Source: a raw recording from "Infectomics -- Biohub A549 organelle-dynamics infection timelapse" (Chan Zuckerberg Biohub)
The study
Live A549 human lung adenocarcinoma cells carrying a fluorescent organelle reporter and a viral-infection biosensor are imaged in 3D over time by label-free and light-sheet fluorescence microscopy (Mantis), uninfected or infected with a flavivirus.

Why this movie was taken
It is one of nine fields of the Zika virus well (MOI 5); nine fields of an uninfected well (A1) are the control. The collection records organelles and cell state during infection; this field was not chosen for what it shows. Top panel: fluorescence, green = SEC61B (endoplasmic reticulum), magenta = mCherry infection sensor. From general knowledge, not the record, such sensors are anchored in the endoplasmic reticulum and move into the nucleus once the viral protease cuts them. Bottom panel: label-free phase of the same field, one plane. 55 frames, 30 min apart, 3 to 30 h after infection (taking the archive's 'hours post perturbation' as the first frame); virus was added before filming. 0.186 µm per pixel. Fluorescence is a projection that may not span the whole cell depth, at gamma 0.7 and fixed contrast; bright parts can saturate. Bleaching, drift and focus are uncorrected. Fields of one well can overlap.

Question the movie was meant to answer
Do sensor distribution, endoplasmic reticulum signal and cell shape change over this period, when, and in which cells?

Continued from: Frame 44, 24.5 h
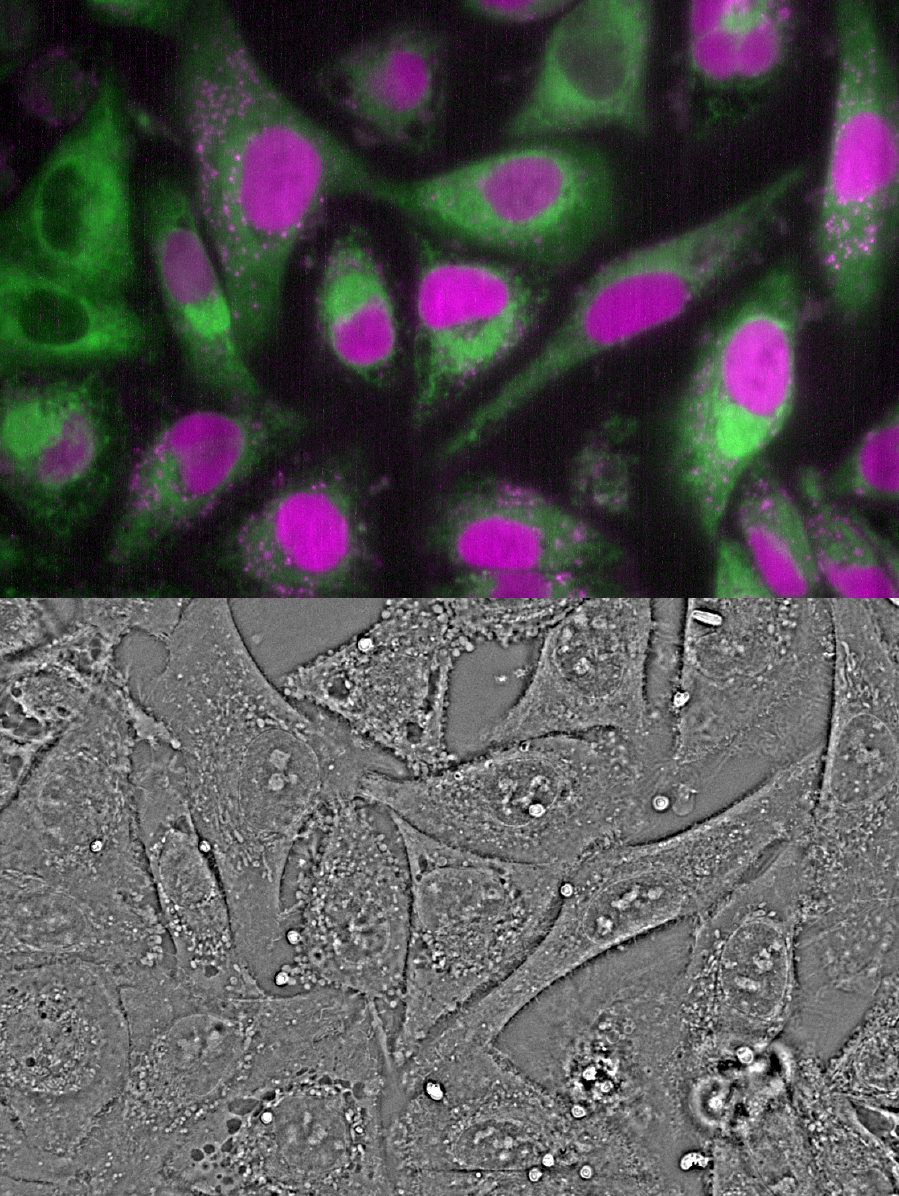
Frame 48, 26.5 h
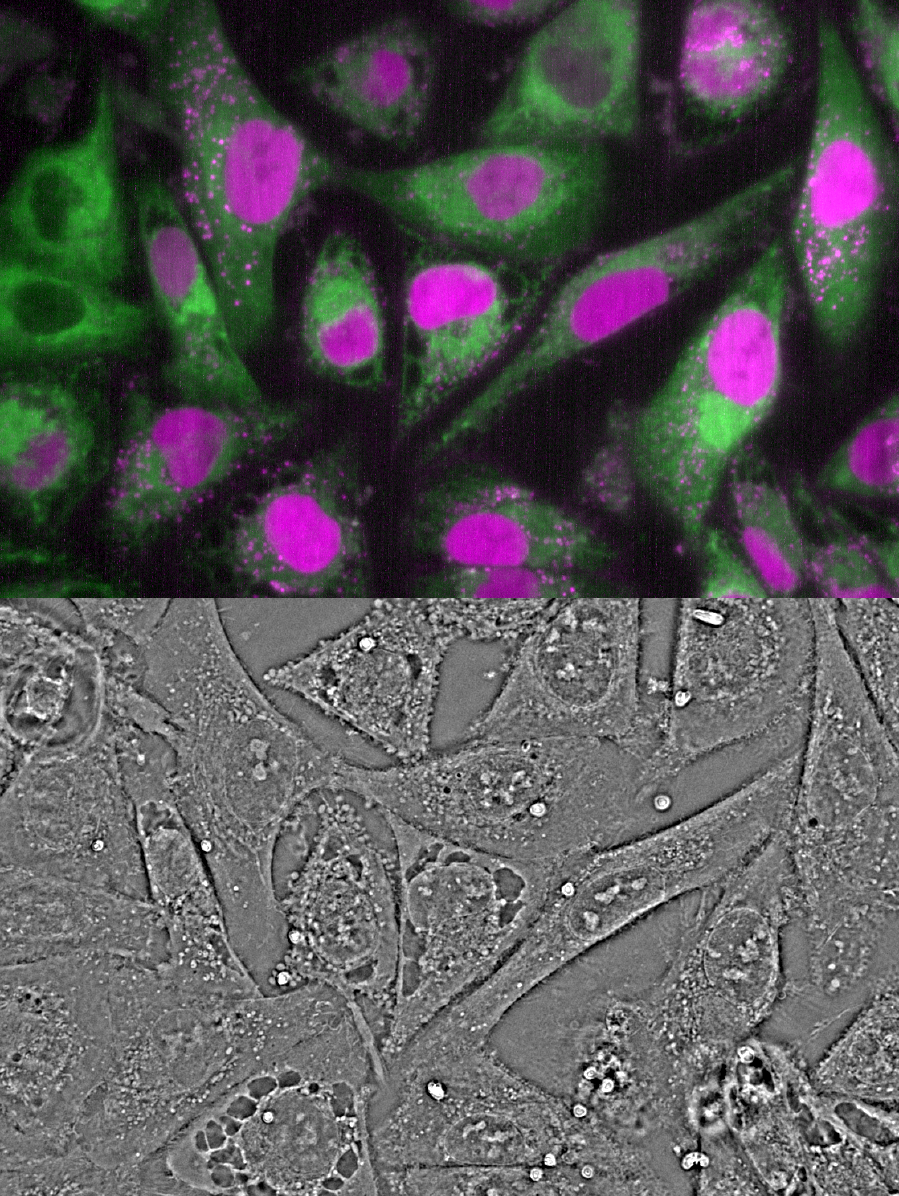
Vacuolation now spreads and intensifies, the clearest late change in cell architecture so far. In the bright-nucleus cell at the bottom, the marginal vacuoles multiply and swell until by 25.5-26.5 h they nearly encircle the nucleus. The right-hand first daughter gains a similar crescent from about 25.0 h, and its sister shows some by 26.5 h. There SEC61B runs as strands around dark gaps, so the vacuoles either are dilated ER or displace it; lumens without SEC61B cannot decide, since SEC61B is a membrane protein. The uninfected fields show no comparable vacuoles at this age, which ties them to infection. Extensive ER-derived vacuoles ending in paraptosis-like death occur in other Zika-infected cells (PMC6971992), but swollen endolysosomes would look similar.

The vacuolated cells keep mCherry in their nuclei, so they have not lysed. The dark-nucleus cells show no comparable vacuoles, but neither does the bright-nucleus diagonal cell, so nuclear sensor alone does not predict them.

The dense juxtanuclear ER loosens in the first daughters yet persists in the oval cell. The multilobed nucleus becomes obscured by puncta as its cell looks more compact. Sharper puncta at 26.0 h probably reflect focus.

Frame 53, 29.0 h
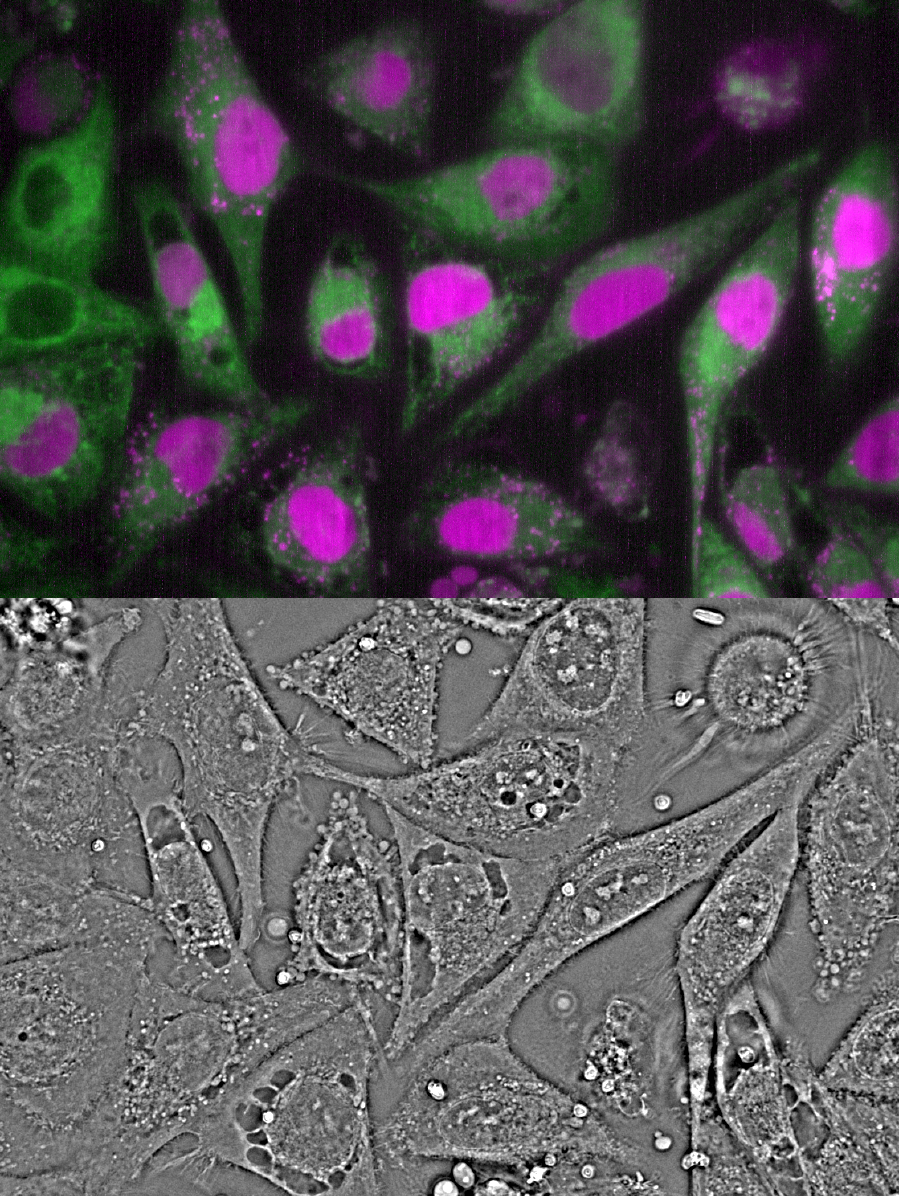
Another cell dies, and the cell with the multilobed nucleus rounds up, probably entering mitosis. At the bottom edge, a cell with strong nuclear mCherry is intact at 26.5 h but shrinks amid large blebs by 27.0 h, its mCherry later held in detached rounded bodies. A cell cut by the top-left corner also becomes refractile debris by 27.5 h. In the multilobed cell, nuclear mCherry disperses between 27.0 and 27.5 h, consistent with envelope breakdown, and by 28.0 h it is a sphere on retraction fibres, its ER and puncta clustered centrally. It has not divided by 29.0 h, longer than the earlier mitoses took. An abnormal chromosome or centrosome number could delay its spindle, but with no plate visible, pre-lethal rounding remains possible.

The oval cell pulls in its lower body, leaving a long tail, and from 27.5 h its compact ER mass spreads into it. That mass therefore depended partly on cell shape, weakening my case for a fixed viral replication zone. The punctate cell at the right edge shortens, crowds its puncta beside the nucleus and shows small blebs by 29.0 h, perhaps early stress.

The largest vacuoles now swell in two cells beside the old corpse, reaching roughly 10 µm and squeezing ER and nucleus into a compact core. Others spread to the ER-rich cell above the diagonal cell and to the small capped cell, but become fewer in the bottom cell, so they can regress. The dark-nucleus cells still lack them.

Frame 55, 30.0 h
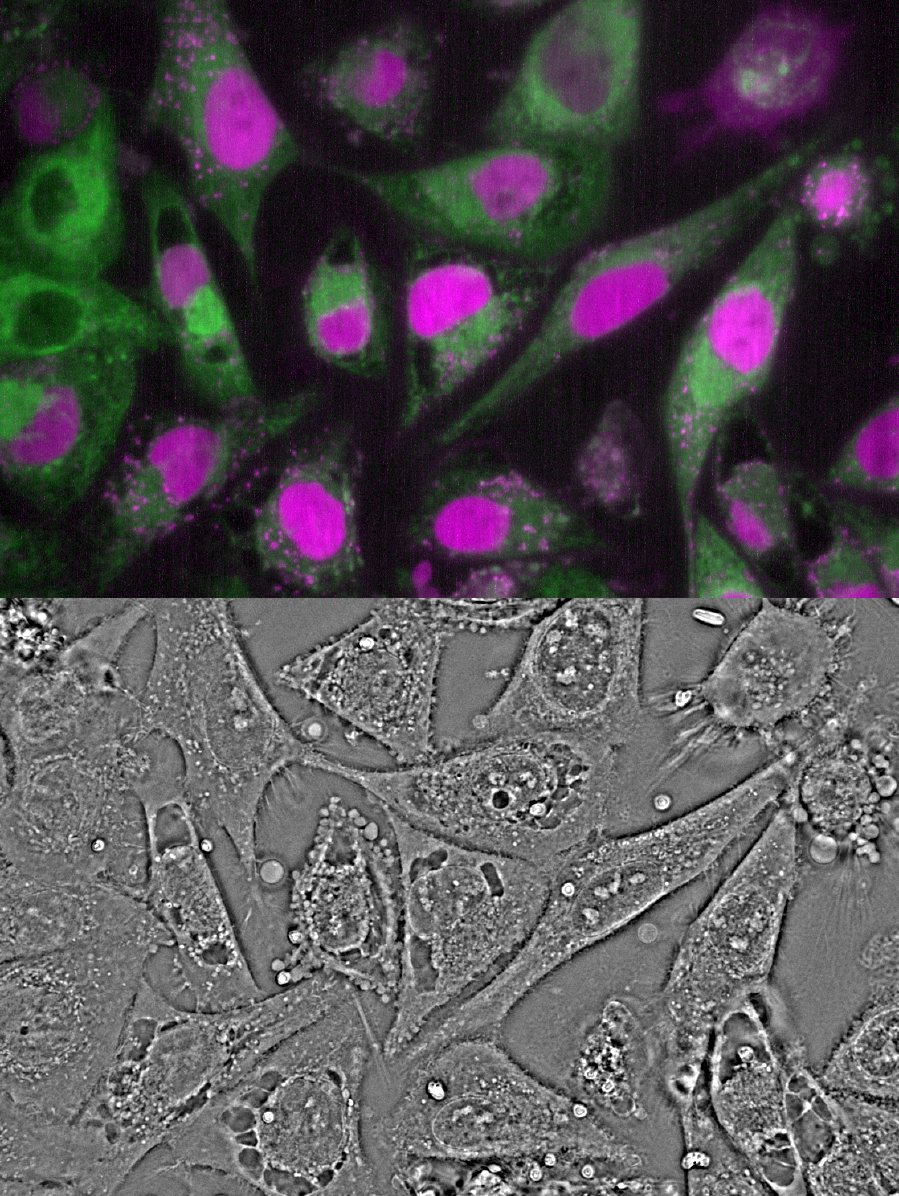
A further death and a probable failed division close the movie. The punctate cell at the right edge, with one of the brightest mCherry nuclei, is still spread at 29.5 h; by 30.0 h it has collapsed into a blebbing body, its mCherry concentrated in a shrunken nucleus amid crowded puncta. This resembles the deaths at 23.0 and 27.0 h, which also followed strong nuclear mCherry, and suggests that its earlier small blebs were a warning. Infection-driven apoptosis is plausible.

The cell with the multilobed nucleus bulges into large blebs at 29.5 h, then partly flattens by 30.0 h as one body. Its mCherry stays cytoplasmic, so the plasma membrane still retains it, but no nucleus has refilled. Mitotic slippage or failed cytokinesis fits best, though death could still follow.

The oval cell broadens again, its juxtanuclear ER persisting, while the punctate cell at lower left gains peripheral vacuoles. The dark-nucleus cells lack them.

Uninfected cells at 30 h still keep nuclear mCherry below the cytoplasm, at roughly 0.3-0.65 of it against 2.4-4.7 in survivors measured here, and show no comparable vacuoles or piled-up corpses. The nuclear rise and vacuolation are therefore well above baseline; the deaths fit Zika damage, but they are few and their cause is not shown.

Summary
A549 cells build membrane proteins in an ER marked by SEC61B, where Zika also replicates; cleavage by its protease should send mCherry into nuclei. At 3-6.5 h, cells spread, move and divide, with mCherry in the cytoplasm, both diffuse and in puncta, and nuclei dimmer. Nuclear mCherry starts to climb at about 7.5-9.5 h, exceeds the cytoplasm in nearly all reporter-bearing cells by 12.5 h, and keeps rising; uninfected nuclei stay dim. Divisions finish by about 18 h, although uninfected cells still enter mitosis late; mCherry leaves the nucleus at mitosis and refills the daughters' nuclei, as a soluble, importable pool would. From about 16 h, several cells gather ER into a dense juxtanuclear mass, which fits viral remodelling, although it can loosen when the cell changes shape. Marginal vacuoles appear from 22 h, spread after 25 h, and regress in one cell. Blebbing deaths begin by 9.5, 23.0, 27.0 and 30.0 h, and a corner cell breaks up by 27.5 h; those at 23.0, 27.0 and 30.0 h follow strong nuclear mCherry, the first does not. The cell with the multilobed nucleus rounds by 28 h and re-flattens undivided at 30 h.

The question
Largely yes for the sensor, partly for ER and shape. The nuclear-to-cytoplasmic mCherry ratio goes from about 0.3-0.8 at 3 h to 1.2-1.9 at 12.5 h and 2.4-4.7 at 30 h in surviving measured cells (diagonal, first daughters, oval), while in uninfected fields it stays near 0.6 or lower. Protease cleavage is the best explanation; a related sensor in dengue-infected cells also turned on at about 8 h and not in mock cells (PMC9640912). The two ER-bright cells at the left edge stay dark but show little sensor, so they may be unable to report. Field-wide SEC61B roughly halves by 12.5 h, but equally in uninfected fields, so it is not an infection effect. ER condenses beside nuclei in the oval cell, first daughters, small capped cell and lower-left cell (23.0 h); uninfected cells show few such compact masses, but so does another Zika field. Late vacuolation and collapse (23.0-30.0 h) have no counterpart of this extent in the uninfected fields examined, though deaths are few.

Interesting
1. Vacuole lumens lack SEC61B and mCherry, reach roughly 10 µm in cells beside the old corpse, and diminished in one cell before 30 h. They could be dilated ER, as reported for Zika (PMC6971992), or swollen endolysosomes or macropinosomes; I am confident they form and depend on infection, unsure of their origin. A luminal ER marker, LAMP1 and dextran uptake would separate these.

2. Cytoplasmic mCherry puncta thin out as nuclei brighten between 9.5 and 23 h, while uninfected fields keep more of theirs, so sensor may be rerouted from degradation or aggregates into the nucleus. Puncta are numerous again by 26.5 h in all fields, when focus or imaging changed, so confidence is low to moderate. Full-depth quantification, LysoTracker and a cleavage-resistant sensor would test it.

3. The cell with the multilobed nucleus, abnormal since 3 h, re-flattens without dividing or refilling a nucleus. Mitotic slippage or failed cytokinesis is likely, perhaps from extra chromosomes or centrosomes rather than infection; confidence is moderate because filming ends there. Histone and centrosome markers and longer filming would tell.

